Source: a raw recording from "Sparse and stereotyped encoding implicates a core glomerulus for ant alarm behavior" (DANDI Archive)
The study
The authors image odour-evoked calcium signals in the antennal lobe, the brain's first smell centre, of living clonal raider ants (Ooceraea biroi). They ask how alarm pheromones are represented across its glomeruli and how alike this is between individuals.

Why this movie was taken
It is one of many recordings in which ants received an alarm pheromone, a general odorant or paraffin oil (negative control); nobody chose it for what it shows. Here a worker 97-104 days into adulthood (ie1-DsRed, ObirOrco-QF2, 15xQUAS-GCaMP6s) is given 3% 4-methyl-3-hexanol, an alarm pheromone, from 2.3 to 7.3 s. GCaMP6s in olfactory sensory neuron axons brightens as calcium rises. Two-photon imaging of the right lobe; up is lateral, right is anterior, though the picture may be rotated or mirrored. Left panel: fluorescence, dim planes brightened. Right panel: largest dF/F among the planes against the first two volumes, black 0% or less to white +205%; falls are not shown, and movement or depth drift can cause speckle, patches or bright edges. Maximum projection of 8 of 33 planes (35-140 µm deep, 15 µm apart), so depth is lost. Sideways movement corrected per plane; bleaching not corrected. 40 volumes, about 1.2 s apart, 0 to 47.18 s; 0.385 µm per pixel.

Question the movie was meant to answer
Does fluorescence in the antennal lobe change around the odour pulse, and if so where, when and for how long?

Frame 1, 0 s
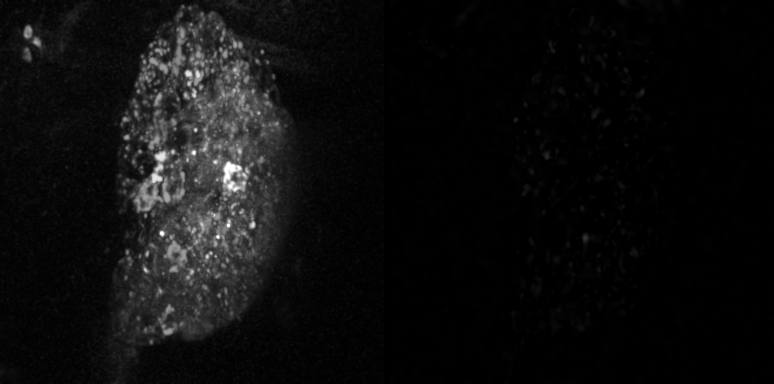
The antennal lobe is at rest, about 2 s before the alarm pheromone arrives. Olfactory sensory neurons in the antenna carry odorant receptors that work with the co-receptor Orco. Odour binding opens these channels, and the neurons fire spikes along the antennal nerve into the lobe. In insects generally, axons sharing a receptor converge on one glomerulus, where they contact projection neurons and local interneurons; this ant has roughly 500 glomeruli. GCaMP6s is driven through Orco, so it reports calcium entering sensory axons and their terminals, the lobe's input rather than its output. The test is whether 4-methyl-3-hexanol recruits many glomeruli or a select few, and how long their calcium stays raised.

Resting GCaMP6s already outlines the elongated lobe, with diffuse neuropil and many brighter spots and clumps. These are probably dense or strongly expressing axons, perhaps with some autofluorescent granules; their brightness alone does not show activity. The dF/F map has only faint, scattered specks and no glomerulus-sized patch. That is expected, since this volume is half of its own baseline, so any steady spontaneous firing is hidden in the reference. The specks probably reflect noise or slight movement.

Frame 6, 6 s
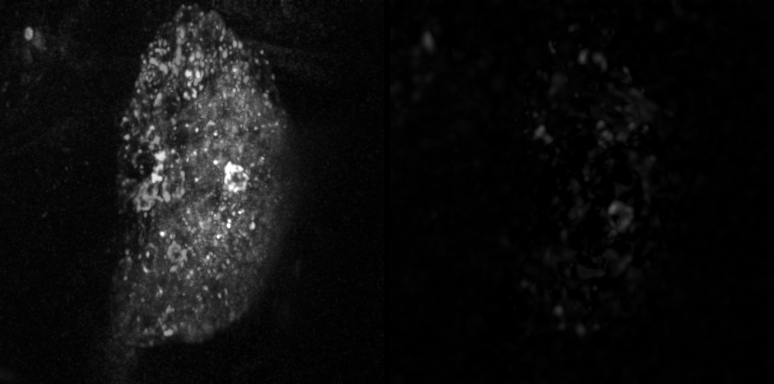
The sensory axons have had roughly 3.7 s of nominal alarm pheromone, but no glomerulus yet shows a convincing, sustained calcium rise. Faint dF/F patches appear near the lateral end of the lobe around odour onset. A curved band then brightens along the medial end at about 4-5 s and is nearly gone by 6 s, with the odour still on. Receptor input could adapt, but the band follows the lobe's margin and has a bright rim, so a brief shift in tissue depth is the likelier cause. Supporting this, the bright bodies outside the lobe also change shape and number in view.

At 6 s a weak, glomerulus-sized ring stands out beside the brightest resting clump, on its medial side. It might be axon terminals around a glomerular rim beginning to respond, since GCaMP6s would lag and blur fast spiking. It is a single volume at low amplitude, so it needs to persist or grow. A broad recruitment of Orco neurons is not seen so far.

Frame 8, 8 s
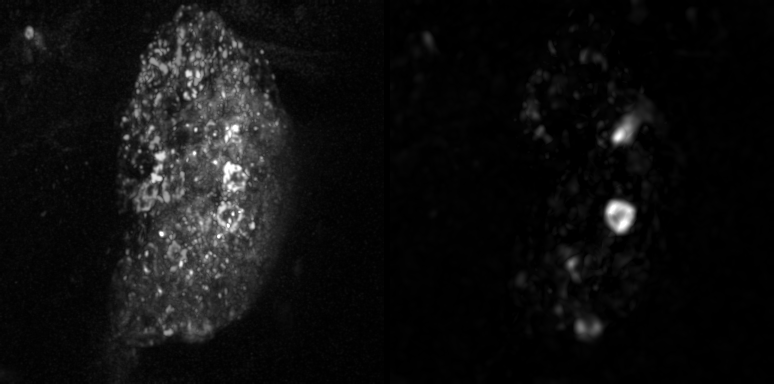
Sensory axons in a few glomeruli are now responding strongly to the alarm pheromone, while most of the lobe stays near baseline. The faint ring seen earlier is confirmed as a real response: its mean dF/F climbs from about 25% at 6 s to 80% and then 140%, and the ring now shows in raw fluorescence too. Its bright rim and dimmer centre fit the honeybee, where sensory branches are mostly restricted to the outer region of a glomerulus (PMC4148592). A second site, lateral to it, brightens in step to about 100%, and a cluster of bright terminals appears there in raw fluorescence, so it is equally convincing.

A two-lobed patch at the medial end rises with them to nearly 50%. It lies on the lobe's margin, but the tissue sits at almost its starting depth, and raw fluorescence there has risen by about half, so receptor input is likelier than movement. A weaker spot in the medial half, posterior to the ring, may be joining.

Such sparse recruitment suggests that few receptor types are strongly driven by this odour at 3%. Calcium is still rising about a second after the nominal odour offset. Odour travel and clearance, with slow GCaMP6s decay, probably explain this and the late onset.

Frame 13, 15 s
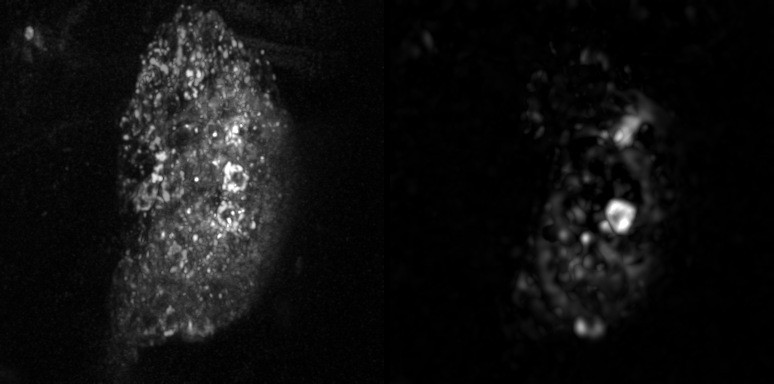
Sensory axons in the ring-shaped glomerulus keep their calcium high almost 8 s after the nominal odour offset, with no clear decay. GCaMP6s usually falls over a few seconds or less, so the indicator alone probably cannot explain this plateau. Either pheromone lingers around the antenna or its receptors, or the neurons keep firing; these frames cannot separate the two. The lateral site holds near 118% until about 12 s, then dims to about 95% by 15 s while its axons stay bright in raw fluorescence, so its decline is slight. The medial two-lobed patch holds at about 40-60%, again in raw fluorescence as well, which makes it a third likely response.

A fourth site may have joined. A posterior patch reaches about 65-73% at 10-12 s and is nearly gone by 13 s. In those three volumes the tissue sits at depths already sampled before the response, at 1 s and 4-5 s, when the same structures were much dimmer, so movement alone does not account for the rise. Its loss at 13 s is probably a change of view: a weak mesh spreads through the medial half in that step and the brightest resting clump opens into a hollow ring. The weak spot in the medial half is too mixed with this mesh to judge.

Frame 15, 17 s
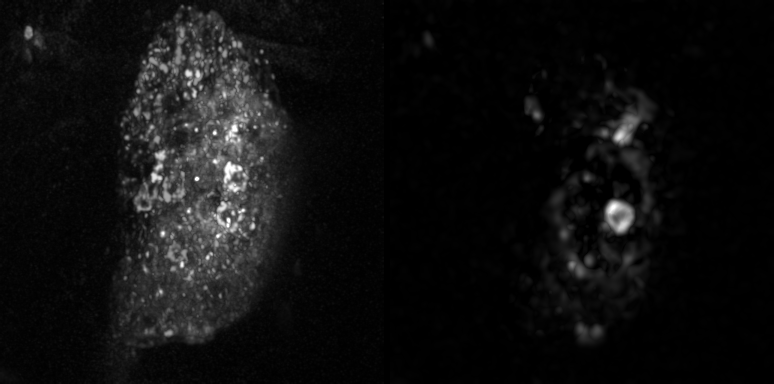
Sensory axons of the ring-shaped glomerulus still hold raised calcium almost 10 s after nominal odour offset, but less than before. The ring is nearly steady at 16 s, then falls from about 140% to 115% at 17 s, with a more even rim and darker core, and it dims in raw fluorescence too. This is probably the first sign of decay as receptor drive wanes, but one volume cannot show it, because the tissue shifted in the same step. The medial mesh collapses to faint arcs, its small bright spots vanish, and posterior resting structures change outline in raw fluorescence.

The lateral site is streaky and only slightly dimmer than at 15 s. The medial two-lobed patch drops from about 57% to 31%; some of this is the change of view, but the patch survives the loss of the mesh, as a true response should. The posterior patch reappears at 17 s exactly where it stood at 10-12 s, at about half its former strength. Its return in a matching view suggests that its axons had been out of view rather than silent, and that their calcium is falling.

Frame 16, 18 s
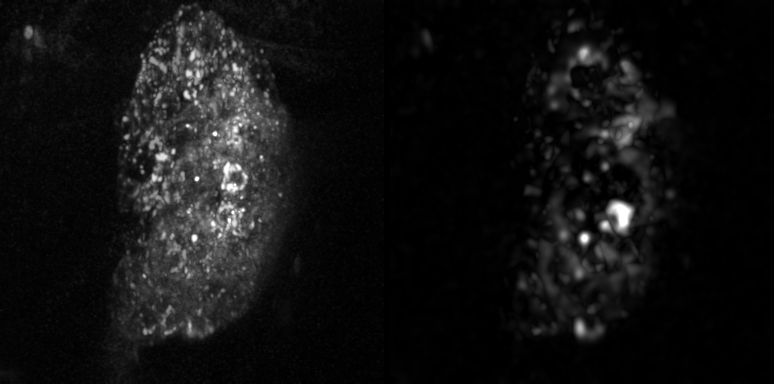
Sensory axons in the ring-shaped glomerulus still hold high calcium about 11 s after nominal odour offset, but this view cannot show whether the dimming at 17 s has continued. The jump to a brighter, lopsided, partly filled profile is probably not a new burst of firing. In the same step the glomerulus loses its neat outline in raw fluorescence and nearby posterior clumps disappear, as if the imaging planes now cut the tissue at a different depth.

Weak dF/F patches appear across the lobe at once, including a halo around a dark hole at the lateral end. Delayed recruitment through many receptor types is unlikely to begin so abruptly this late; movement explains it better. The compact spot posterior to the ring matches a bright resting punctum, probably not a glomerulus. The lateral site dims and broadens, the medial patch becomes a brighter cup, and the posterior patch leaves the view, so none of these gives a reliable time course here.

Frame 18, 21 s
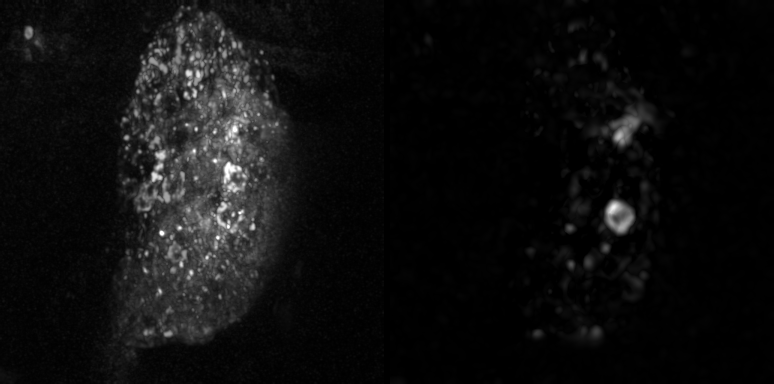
Sensory axons in the ring-shaped glomerulus still hold raised calcium more than 13 s after nominal odour offset, but it is falling. The distorted profile persists almost unchanged at 19 s, then at 21 s the glomerulus regains an even rim and dimmer core, and its outline returns in raw fluorescence. The drop from 18-19 s comes with this realignment, but the closely matching view at 17 s is a fair reference: against it the ring has gone from about 115% to 95%, and raw fluorescence falls with it while the lobe as a whole barely changes. Waning receptor drive or odour clearance would explain that.

In the same step, the weak patches across the lobe, the lateral halo and the compact posterior spot nearly all vanish. Receptor types with different kinetics would be unlikely to switch off together within one volume, so a return of the tissue toward its earlier depth explains this better.

The lateral site sharpens into a bright spot with a streak toward the anterior margin, a little below its level at 17 s. The medial patch shrinks from about 31% to 18% over the same comparison, so its input seems to be fading faster than the ring's.

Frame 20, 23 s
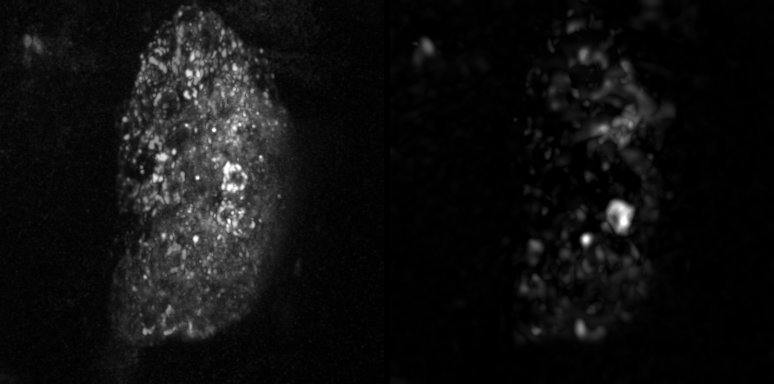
Sensory axons in the ring-shaped glomerulus still hold high calcium nearly 16 s after nominal odour offset. From 21 to 22 s the ring keeps the same even outline with little change in brightness, so over that step there is no clear decay. Its brighter, lopsided profile at 23 s is probably not renewed firing, because it repeats the view at 18 s: the halo around the lateral dark hole, the compact spot posterior to the ring and the medial cup all return with it.

A structure outside the lobe changes shape and brightens in dF/F in the same step, which receptor input to glomeruli would not readily explain. This recurrence suggests that the brain moves back and forth in depth, perhaps through muscle or haemolymph pumping. The mesh that spreads at 22 s probably belongs to this movement too. The lateral site gains a posterior spot, then its main body dims and fragments, so its decline cannot be separated from the shift.

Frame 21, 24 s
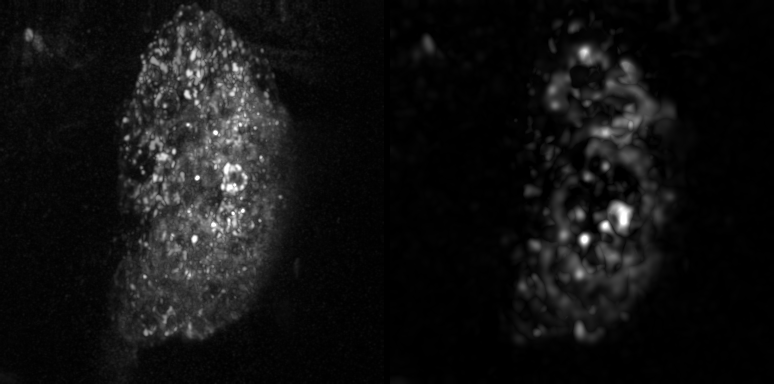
Sensory axons in the ring-shaped glomerulus remain strongly calcium-loaded almost 17 s after nominal odour offset. Their dF/F stays high and lopsided, with little change from 23 s. In raw fluorescence, however, the glomerulus breaks up further into separate bright spots, so this view supports a persisting response but cannot test for slow decay.

The weak mesh now covers much of the lobe, with arcs around dark, unresponsive areas and a stronger lateral halo. Late recruitment of many receptor types would be surprising this abruptly, so the brain has probably shifted further in depth, bringing brighter axon bundles or neuropil borders into the sampled planes. A compact spot appearing against the ring's posterior-medial edge, and several smaller ones nearby, look more like resting puncta than new glomeruli. A structure outside the lobe again changes shape and brightness, as movement predicts.

The lateral site keeps its streak and fragmented body, so its input may persist, but the surrounding mesh hides its true amplitude.

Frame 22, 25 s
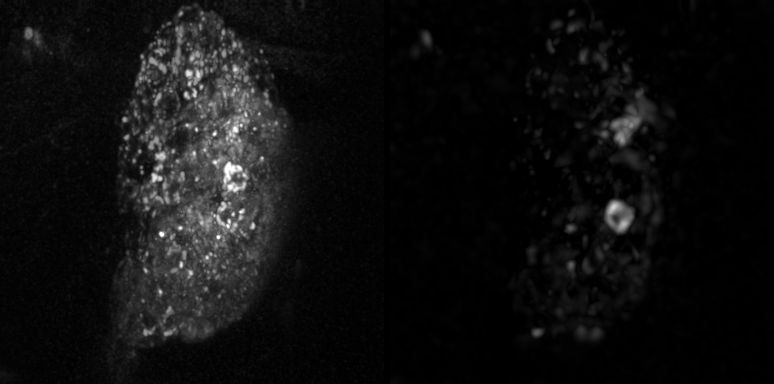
Sensory axons in the ring-shaped glomerulus still hold raised calcium about 18 s after nominal odour offset, and this view shows it more securely than the last two. The glomerulus is again a closed rim around a dimmer core, and its outline gathers back together in raw fluorescence. The fall from 24 s comes with the realignment, but the ring, at about 84%, is also dimmer than in the similar views at 21-22 s, where it stood near 95%. Slowly waning drive or odour clearance therefore continues.

The mesh, the lateral halo and the compact spots near the ring collapse within this one volume, while the ring and the lateral site remain. Movement accounts for that split better than many receptor types switching off together, and it supports treating these two sites as the longest-lasting input. The lateral site regains a compact, lobed body with a fainter extension to the anterior margin, and is almost as bright as at 21-22 s, so its fragmentation at 23-24 s was probably not a loss of input. The medial patch is down to small marginal spots at about 20%, as at 21 s, so little of its response is left.

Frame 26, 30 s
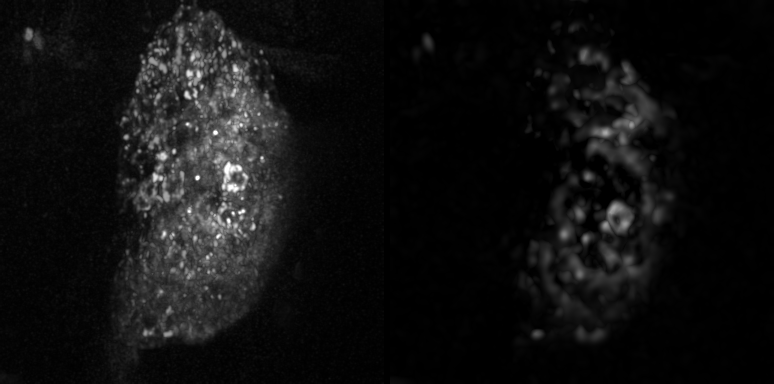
Sensory axons in the ring-shaped glomerulus still hold raised calcium about 23 s after nominal odour offset, and their slow decline continues. The brain's back-and-forth movement allows a fair test, because similar views recur. The ring falls from about 84% at 25 s to 66% in the closely matching view at 29 s, less than half its early plateau, and it is dimmer at 30 s than at 28 s. The lateral site's main body also weakens in both comparisons. The lobe's overall fluorescence hardly changes meanwhile, so uniform bleaching is unlikely to be the whole cause. Odour clearance or falling sensory firing would explain a gradual loss at both sites, though imperfect depth matching could contribute.

The mesh and lateral halo appear at 28 s, collapse at 29 s and return at 30 s, while the medial margin lights up briefly at 27 s. Such reversals fit tissue movement far better than repeated recruitment of many receptor types. At 27 s the view resembles that at 12 s, and the posterior patch shows again in its old place, now at only about 20%. Its axons too seem to be losing their calcium, so the lasting response is mainly in the ring and the lateral site.

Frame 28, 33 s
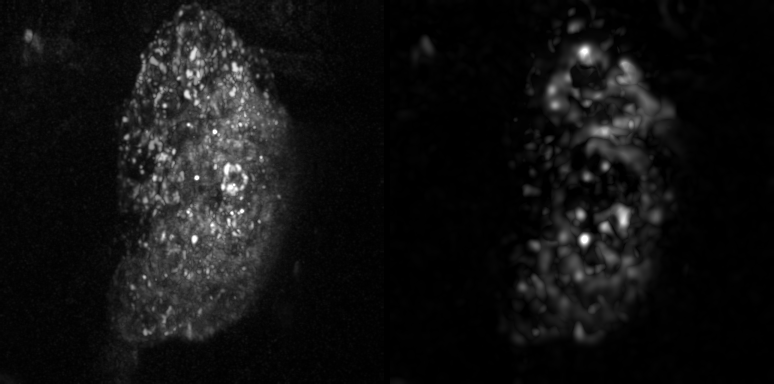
Sensory axons in the ring-shaped glomerulus probably still hold some raised calcium about 26 s after nominal odour offset, but this interval cannot extend the slow decline seen up to 30 s. The closed rim narrows and brightens on one side at 31 s, then by 33 s opens into a bright anterior arc with its posterior-medial part missing. One receptor type's terminals would be unlikely to switch off in only part of their glomerulus that fast, so the tissue has more likely shifted in depth again.

A compact spot posterior-medial to the ring strengthens over both steps, and by 33 s it matches a bright punctum in raw fluorescence. The lateral halo, a spot at its outer edge and the medial mesh strengthen too, while the resting clump's outline changes. These look like displaced resting structures rather than late recruitment. A bright bar just posterior to the lateral site belongs with them: it grows with the halo by 33 s and sits on a punctum that was already visible before the response. The lateral site's own body, anterior to the bar, holds at about 60% by 33 s, so lasting input remains plausible there, but the surrounding halo obscures its amplitude.

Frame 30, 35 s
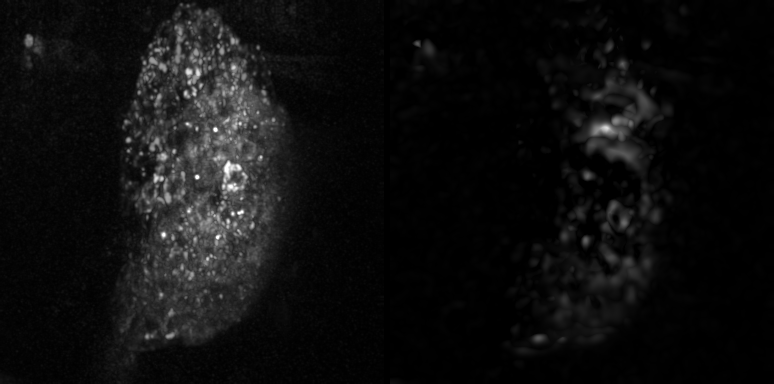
Sensory axons of the ring-shaped glomerulus probably still hold a little raised calcium about 28 s after nominal odour offset, but far less than during the early plateau. At 34 s the partial arc is unchanged; at 35 s the closed rim and dim core return in a single volume. This supports the earlier reading that the missing part was displaced out of view, not silenced. The restored rim is now faint, at about 30%, which fits the slow decline, as odour clears or firing wanes, though imperfect depth matching could also lower it.

In the same step the lateral halo vanishes, the compact posterior-medial spot almost disappears and the medial mesh weakens, again as a shift in the tissue predicts. The bar posterior to the lateral site stays bright and outshines the ring, but it still sits on a bright resting punctum, so it is poor evidence of receptor input. The lateral site's lobed body, just anterior to it, changes little and stays near 60%, so its calcium may now be outlasting the ring's. Broad arcs still surround it, so its amplitude remains uncertain. The new streak along the medial margin is probably an edge effect.

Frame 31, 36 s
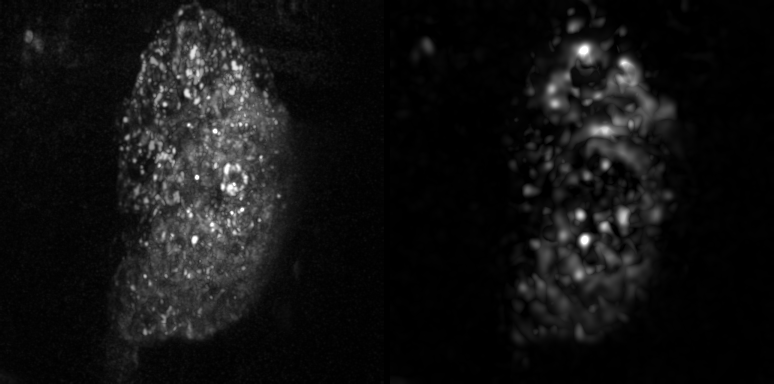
Sensory axons of the ring-shaped glomerulus cannot be assessed about 29 s after nominal odour offset. Their faint closed rim breaks up within one volume, leaving a bright elongated patch on its anterior side and separate compact spots nearby. This is probably another depth shift, not renewed or lost firing. In raw fluorescence, the brightest resting clump opens into a ring of granules, and the strongest compact spot posterior-medial to the ring again matches a bright resting punctum.

The halo around the lateral dark hole returns with intense spots, and the mesh spreads through the medial half. Late recruitment of many receptor types would be unlikely to repeat this earlier pattern so abruptly. The streak along the medial margin vanishes in the same step, supporting an edge effect.

The bar beside the lateral site brightens with the halo, as a displaced resting punctum would. The lateral site's own lobed body keeps its place and a signal near 60% through this change of view. Lasting input there remains plausible, although the surrounding arcs still obscure its amplitude.

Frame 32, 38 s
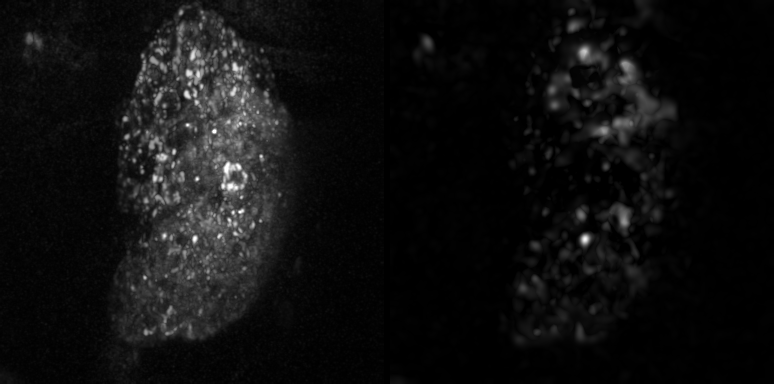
Sensory axons of the ring-shaped glomerulus probably still hold a little raised calcium about 30 s after nominal odour offset. An arc now curves around the glomerulus's anterior side, where only an elongated patch and separate spots showed at 36 s, recalling the incomplete rim at 33-34 s. Recovery of that shape suggests the terminals were displaced from view rather than silenced, but a partial rim cannot show how far the response has decayed.

The medial mesh, the lateral halo and the broad arc medial to the lateral site all weaken in this one volume, again as returning tissue depth predicts. The compact spot posterior-medial to the ring dims less and still matches a resting punctum, so it is probably not a glomerular response.

The bar beside the lateral site dims with the halo and shrinks to a small spot, further support for a displaced punctum. The lateral site's own body, seen as a patch nearer the anterior margin, slips from about 60% to 52%. Input may be waning there, but movement could equally cause this.

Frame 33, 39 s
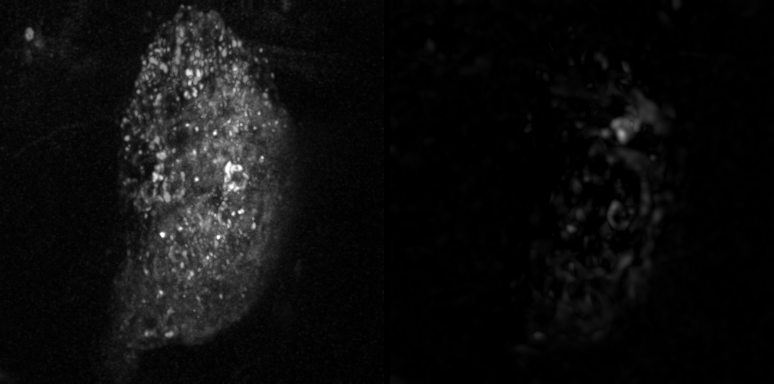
Sensory axons of the ring-shaped glomerulus still hold a little raised calcium about 32 s after nominal odour offset. Their faint, nearly closed rim and dim core return within this one volume, much as at 35 s, so the partial arc at 38 s was a displaced view. The rim is clearly weaker than during the early plateau, which fits slow loss of receptor drive or odour clearance, though depth matching is imperfect.

The lateral site's axons regain a compact, lobed body with a weaker extension toward the anterior margin, resembling the view at 25 s. Its break-up at 38 s was therefore probably movement rather than the waning input I raised, and lasting input there becomes more credible.

The lateral halo and the intense posterior-medial spot all but vanish in the same step, as returning tissue depth predicts. Weak medial mesh and a faint arc anterior to the ring remain, with no convincing new glomerulus.

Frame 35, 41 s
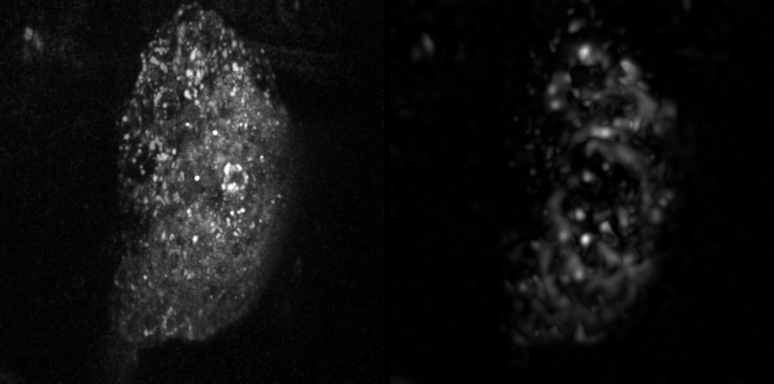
Sensory axons of the ring-shaped glomerulus can no longer be assessed about 34 s after nominal odour offset. Their faint rim keeps only its posterior side at 40 s and is lost among separate spots by 41 s, as the brightest resting clump opens into a ring of granules. The brain has probably drifted in depth again, this time over two volumes: the mesh and posterior arc spread first, then the halo and its intense spots surround the lateral dark hole, much as at 36 s. A structure outside the lobe also changes shape and brightens, which glomerular input would not explain.

The lateral site's lobed body survives at 40 s but loses its main lobe at 41 s, too abruptly beside this shift to read as falling input. The small spot posterior to it grows back into the bright bar as the halo returns, the behaviour of a displaced resting punctum rather than of lasting lateral input.

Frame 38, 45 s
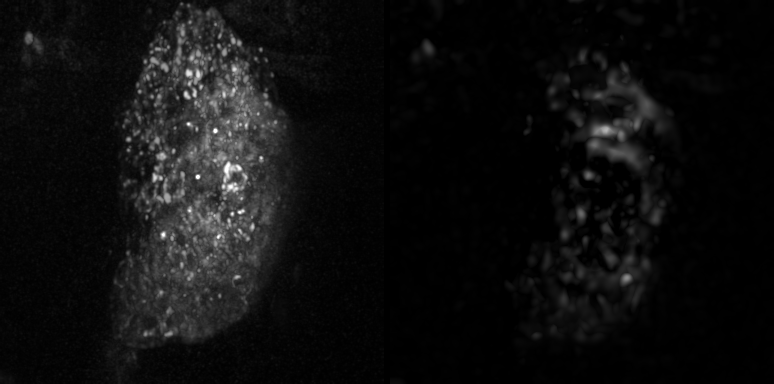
Sensory axons of the ring-shaped glomerulus show no recognisable response nearly 38 s after nominal odour offset, but the view still cannot prove that they have returned to rest. The brain holds its displaced position until 44 s, with the lateral halo, mesh and intense spots nearly unchanged. At 45 s most of these collapse within one volume, as in earlier returns in depth. This time, however, no faint closed rim reappears as it did at 35 and 39 s, only weak separate patches. Further decay of the calcium signal or an incomplete return could each explain this; the resting clump still has a hollow outline, which favours at least some remaining displacement.

The bar beside the lateral site survives the collapse, alongside the broad arc medial to it, and still matches a bright resting punctum. The site's own body is only partly recognisable anterior to the bar, at about 50%, so some input may persist there. A compact spot in the medial half remains at 45 s, too small and late to suggest a newly recruited glomerulus.

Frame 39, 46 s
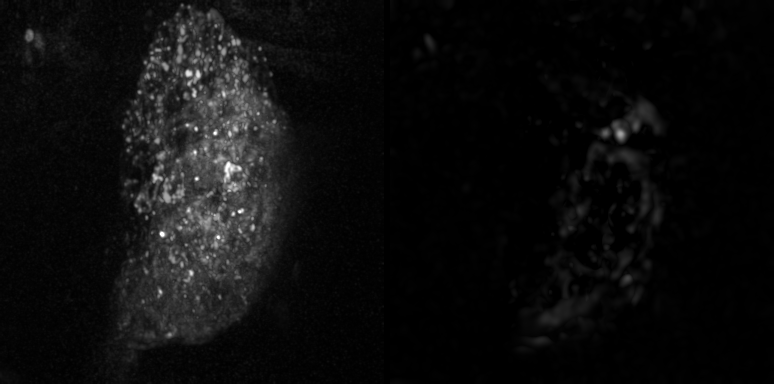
Sensory axons of the ring-shaped glomerulus have probably fallen close to resting calcium by about 39 s after nominal odour offset. The lateral halo and many scattered spots fade in this one volume, and the brightest resting clump looks more compact. The view closely resembles that at 27 s, when the rim was plain at about 65%; now only thin streaks and isolated specks remain there, at less than 5%. An incomplete return in depth therefore explains the missing rim less well than at 45 s. Slow odour clearance or waning firing would produce such a decay, but one volume cannot confirm it. The posterior patch, also visible at 27 s, is gone too, and the medial patch is down to a few per cent.

The lateral site's axons regain a compact, lobed body and an extension toward the anterior margin, as at 25 and 39 s, and stay above their starting level in raw fluorescence, so their calcium probably outlasts the ring's here. The bar shrinks to a small spot in the same step, as a displaced neighbour would. Faint arcs and a streak near the medial margin remain, with no convincing new glomerulus.

